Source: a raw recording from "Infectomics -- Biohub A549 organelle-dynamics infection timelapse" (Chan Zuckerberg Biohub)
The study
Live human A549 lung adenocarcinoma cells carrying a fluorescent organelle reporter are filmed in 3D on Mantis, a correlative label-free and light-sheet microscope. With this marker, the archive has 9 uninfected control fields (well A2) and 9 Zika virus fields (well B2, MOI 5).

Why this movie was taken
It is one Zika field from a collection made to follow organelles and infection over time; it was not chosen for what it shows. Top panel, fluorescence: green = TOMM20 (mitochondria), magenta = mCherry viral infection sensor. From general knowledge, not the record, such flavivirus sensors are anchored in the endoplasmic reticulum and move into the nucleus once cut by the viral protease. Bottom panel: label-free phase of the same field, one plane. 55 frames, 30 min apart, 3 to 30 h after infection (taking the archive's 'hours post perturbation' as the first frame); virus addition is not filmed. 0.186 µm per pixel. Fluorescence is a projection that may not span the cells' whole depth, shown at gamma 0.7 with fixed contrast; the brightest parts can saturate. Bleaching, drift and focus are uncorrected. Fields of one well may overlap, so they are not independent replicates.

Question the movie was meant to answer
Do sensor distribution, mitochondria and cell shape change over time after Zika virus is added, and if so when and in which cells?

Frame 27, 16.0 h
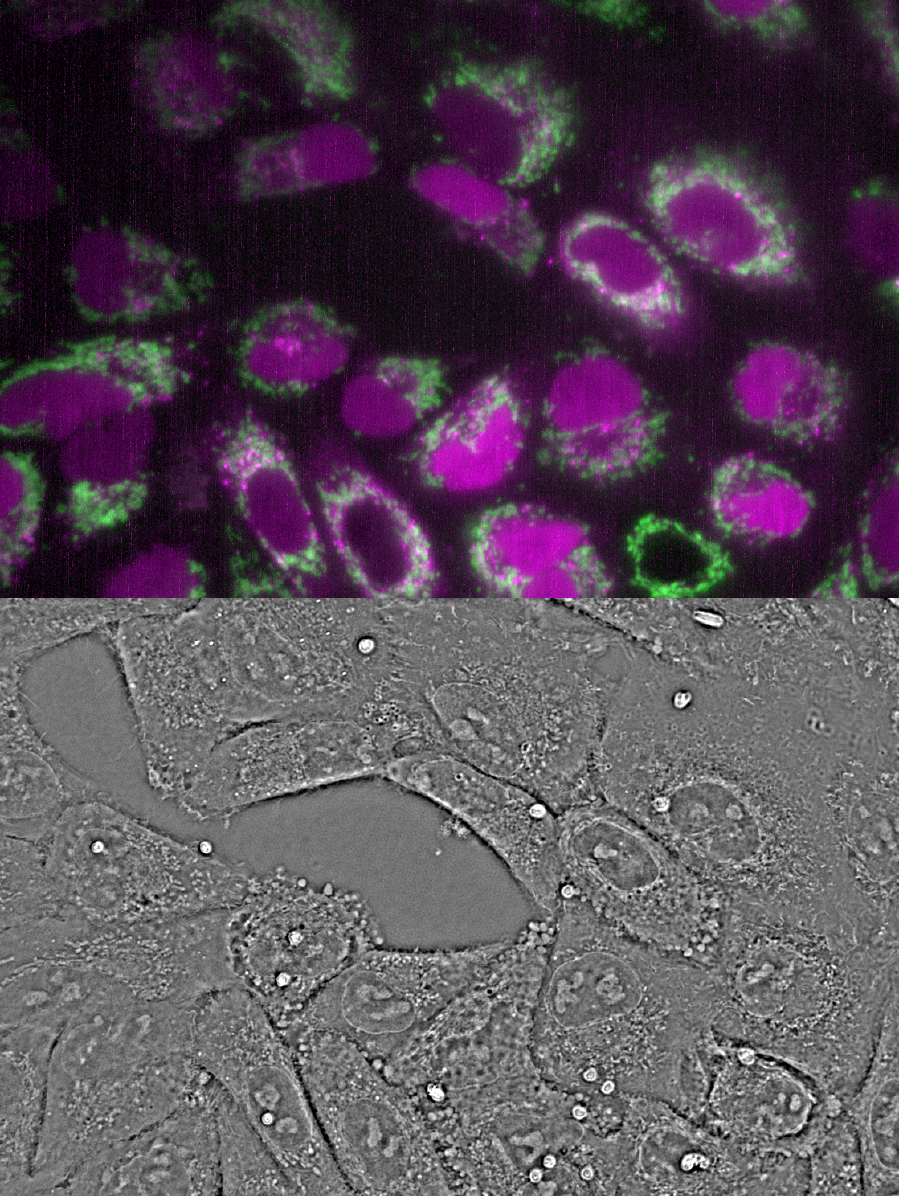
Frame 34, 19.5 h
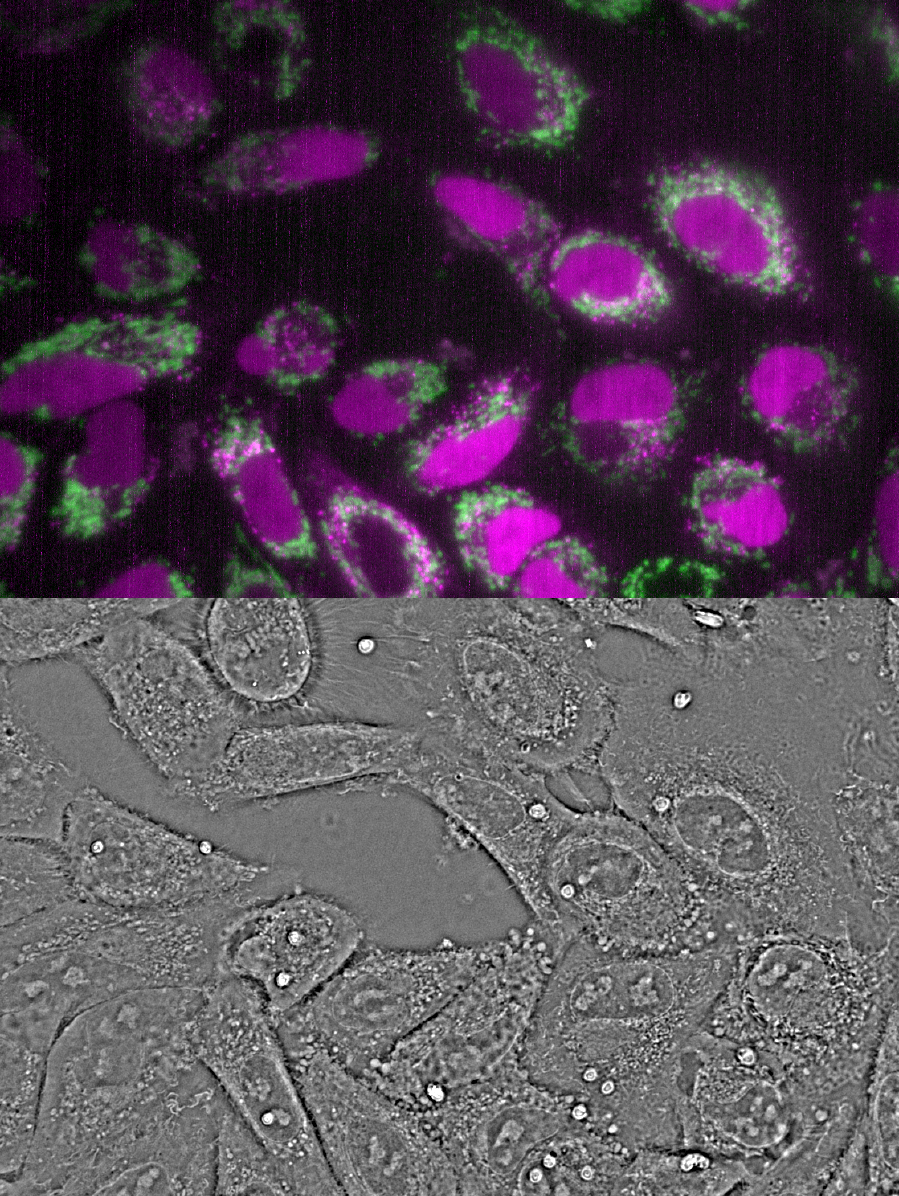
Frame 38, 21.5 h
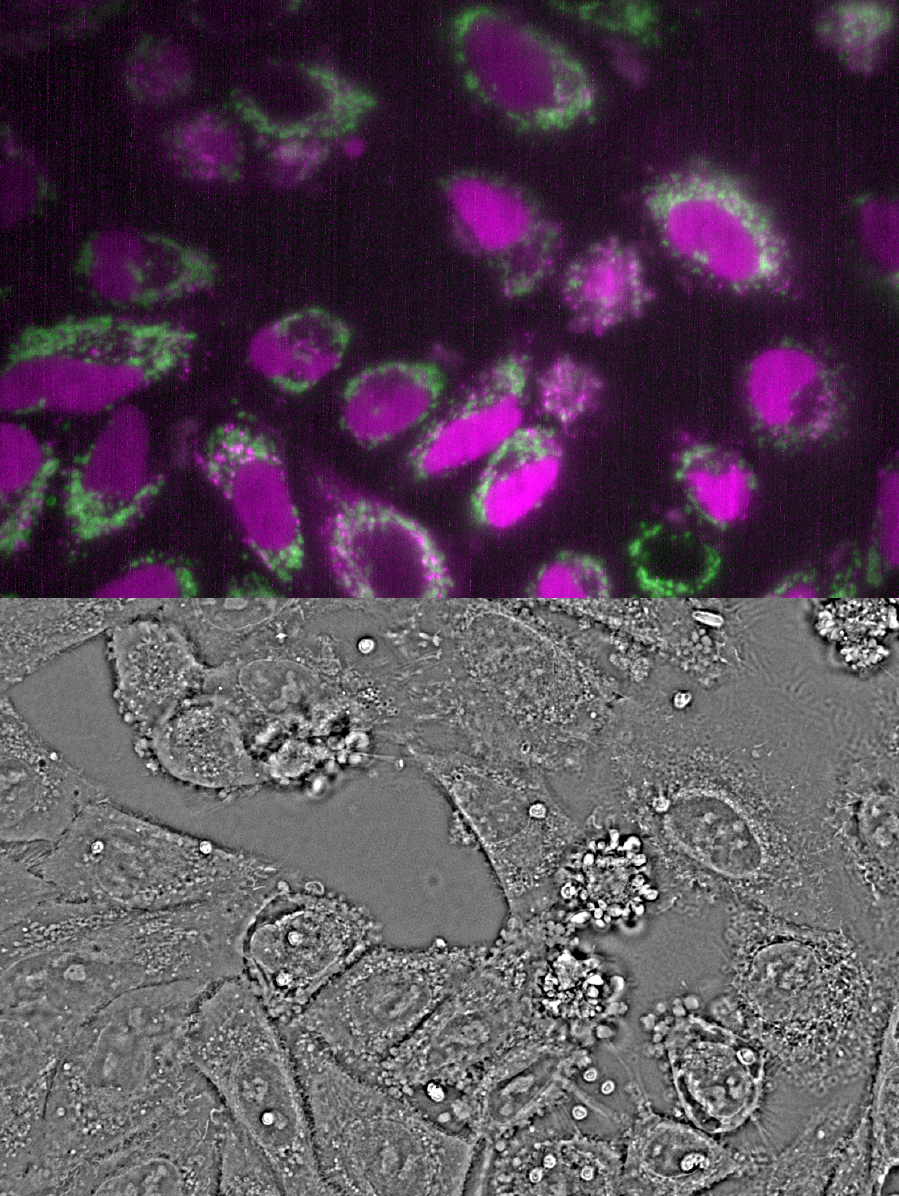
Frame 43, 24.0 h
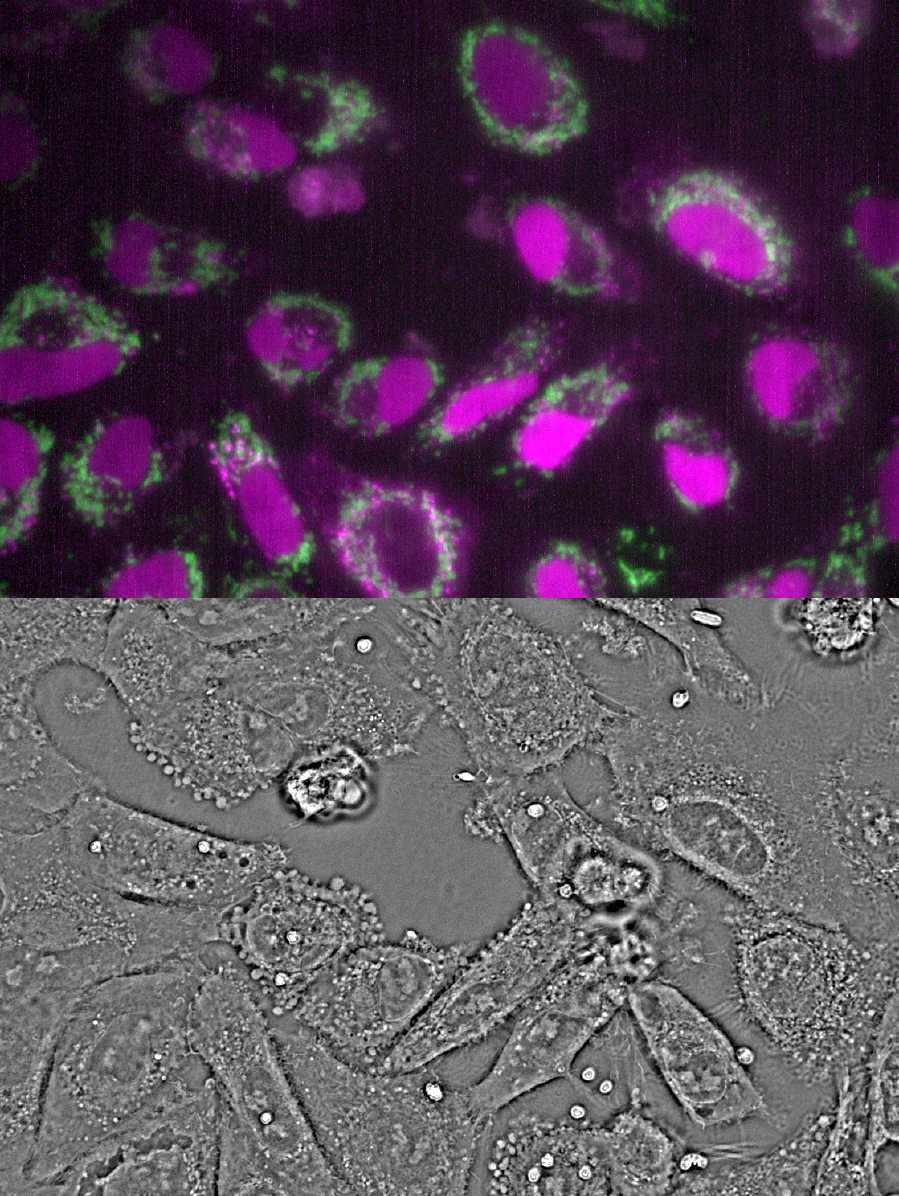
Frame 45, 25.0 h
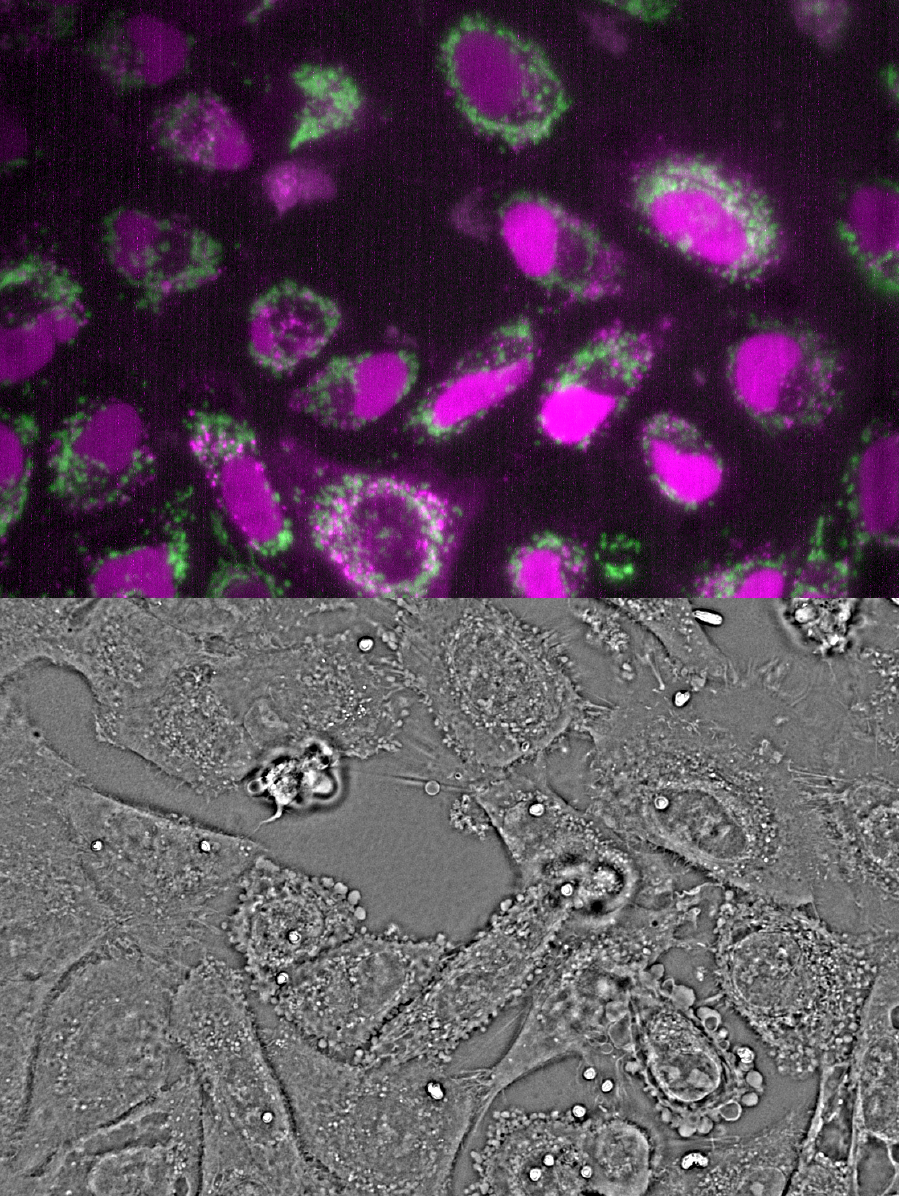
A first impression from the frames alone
A rounded, mitochondria-poor cytoplasmic zone forms against sensor-filled nuclei and flattens or dents them. Frames show: several cells with nuclear sensor gain a compartment rimmed by TOMM20 and sensor puncta. It starts near 13 h in one undivided cell and by 24-30 h leaves kidney-shaped or displaced nuclei. Established knowledge: flaviviruses remodel ER into juxtanuclear replication sites, and other work places Zika vesicles at the microtubule-organising centre in A549 cells (PMC13288479). Inference: a replication compartment stiff enough to deform the nucleus, or an enlarged Golgi-centrosome area. The notes describe the zone, but its identity and timing relative to nuclear filling are unresolved.

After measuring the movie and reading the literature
Mitochondria-poor patch beside nuclei in Zika-infected cells
In some Zika-infected lung cells (8 of 40 infected image crops, from about 6 cells, against 1 of 40 uninfected crops) a rounded patch beside the nucleus loses most of its mitochondria, and some of the neighbouring nuclei are notched; it is probably the known viral replication compartment, but nothing in the movie stains for virus.

What decides this finding cannot be tested here: nothing in the movie stains viral RNA, viral protein, reticulum, Golgi or centrosome, and the shape of control nuclei could not be measured. What follows is what can be seen.

Zika virus rebuilds the endoplasmic reticulum into a factory beside the nucleus. The first reader saw a rounded, mitochondria-poor patch against sensor-filled nuclei. The patch is there in several infected cells from about 13 h. In the one cell measured, in a neighbouring infected field, mitochondrial signal at the spot fell from 119 to 22 in four hours and to 10-17 later, inside a rim 8-10 µm across, and the sensor signal fell as well; the later points were moved to the dimmest spot, which exaggerates the last part of the fall. In shuffled crops scored before unblinding, the patch was clear in 8 of 40 infected and 1 of 40 control crops. Those 8 are about six cells, 7 of the crops come from this movie, and there is one well per condition, so this is support, not proof. An automatic hole detector found more candidates in controls, 70 against 49, though many were nuclei or gaps. Both other infected fields opened contain the patch by eye.

In 5 of 5 cells followed by eye, sensor was in the nucleus before the patch cleared. Two of four outlined nuclei were notched, without a steady trend, and one stayed convex. Control nuclei can be notched too. That the patch dents the nucleus, or is stiff, is untested.

The nearest paper opened, PMC8699624, reports this arrangement in glioma cells: one large Zika compartment beside the nucleus in 23% of infected cells at 12 h and 79% at 24 h, with a bean-shaped nucleus. PMC13288479 finds one-sided vesicle clusters in about 80% of Zika-infected A549 cells at 24 h. A replication compartment is therefore the likeliest explanation, about 72%. Against it, my crops show the patch less often, the reticulum-anchored sensor is depleted inside, and the A549 paper describes mitochondria gathering onto West Nile clusters. Stress before death and an altered Golgi area remain possible.

The projection may omit part of the cell's depth, so missing mitochondria might lie out of view; a sharp rim that moves with the cell argues against this but does not exclude it. What is left as new is the clearing of mitochondria and its order after sensor entry, in a handful of cells. The archive's record reports neither.

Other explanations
1. Enlarged Golgi-centrosome area without virus, about 10%. For: location. Against: juxtanuclear cytoplasm in controls is mostly dense with mitochondria and sensor. Overlaps the main reading, as the published compartment includes both.
2. Stress or pre-death retraction and fragmentation of mitochondria, about 12%. For: several patch cells shrink or die (undivided cell by frame 35, B2_002002 cell by 49). Against: in the latter the rimmed patch lasted frames 33-48.
3. Projection, focus or overlap, about 5%. The projection may miss part of the depth, so mitochondria above or below could be absent from view; no z-stack was available to exclude this. Against: sharp rim over consecutive frames, moving with the cell, granular cytoplasm in phase.
4. Vacuole or inclusion, about 1%. One B2_002002 cell has sharp round voids from frame 1; the patches differ, with puncta inside.
5. For the notch alone: ordinary A549 nuclear indentation. Notched control nuclei exist and were not counted, so this is not excluded.

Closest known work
Nearest: PMC8699624 (passages opened). Same: one large Zika viroplasm beside the nucleus, bean-shaped nucleus, 12-24 h, Fig. 1 and Movie S1. Differs: SNB19 cells with ER and viral stains; mitochondria and a protease sensor do not appear in the passages read.
PMC13288479 (passages opened): A549, one-sided Zika/West Nile vesicles at the MTOC in a vimentin cage; fixed cells; mitochondria colocalise with the cluster at 30 h in West Nile infection, opposite to here.
PMC10754076 (passages opened): live perinuclear main replication compartment in Zika-infected HeLa, rising from 16 h.
PMC13517270 (opening part read): NS3 alone builds a similar compartment.
PMC9640912 (passages opened): ER-anchored sensor entering the nucleus from about 8 h, dengue, U2OS.
PMC5850402 (passages opened): live A549 Zika nuclear reporter.
PMC7381349 (passages opened): mitochondrial fragmentation in Zika infection.
Left as new: clearance of TOMM20 from the patch in live A549 cells, and its order after sensor entry (5 of 5 cells, by eye).

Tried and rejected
- First blinded sheet: nucleus and patch could not be told apart; discarded unscored.
- Hole detector: 49 candidates in infected and 70 in control fields; mixes nuclei, gaps and patches, so not specific, and it went against enrichment.
- Automatic nuclear tracking: jumped between objects; not relied on, including its 0.97-0.98 for the upper-rim daughter.
- Hand-centred outlines are usable late, but not for before/after comparison.
- Control nuclear concavity, cell-by-cell onset fitting, and the remaining two infected and two control movies listed were not done.

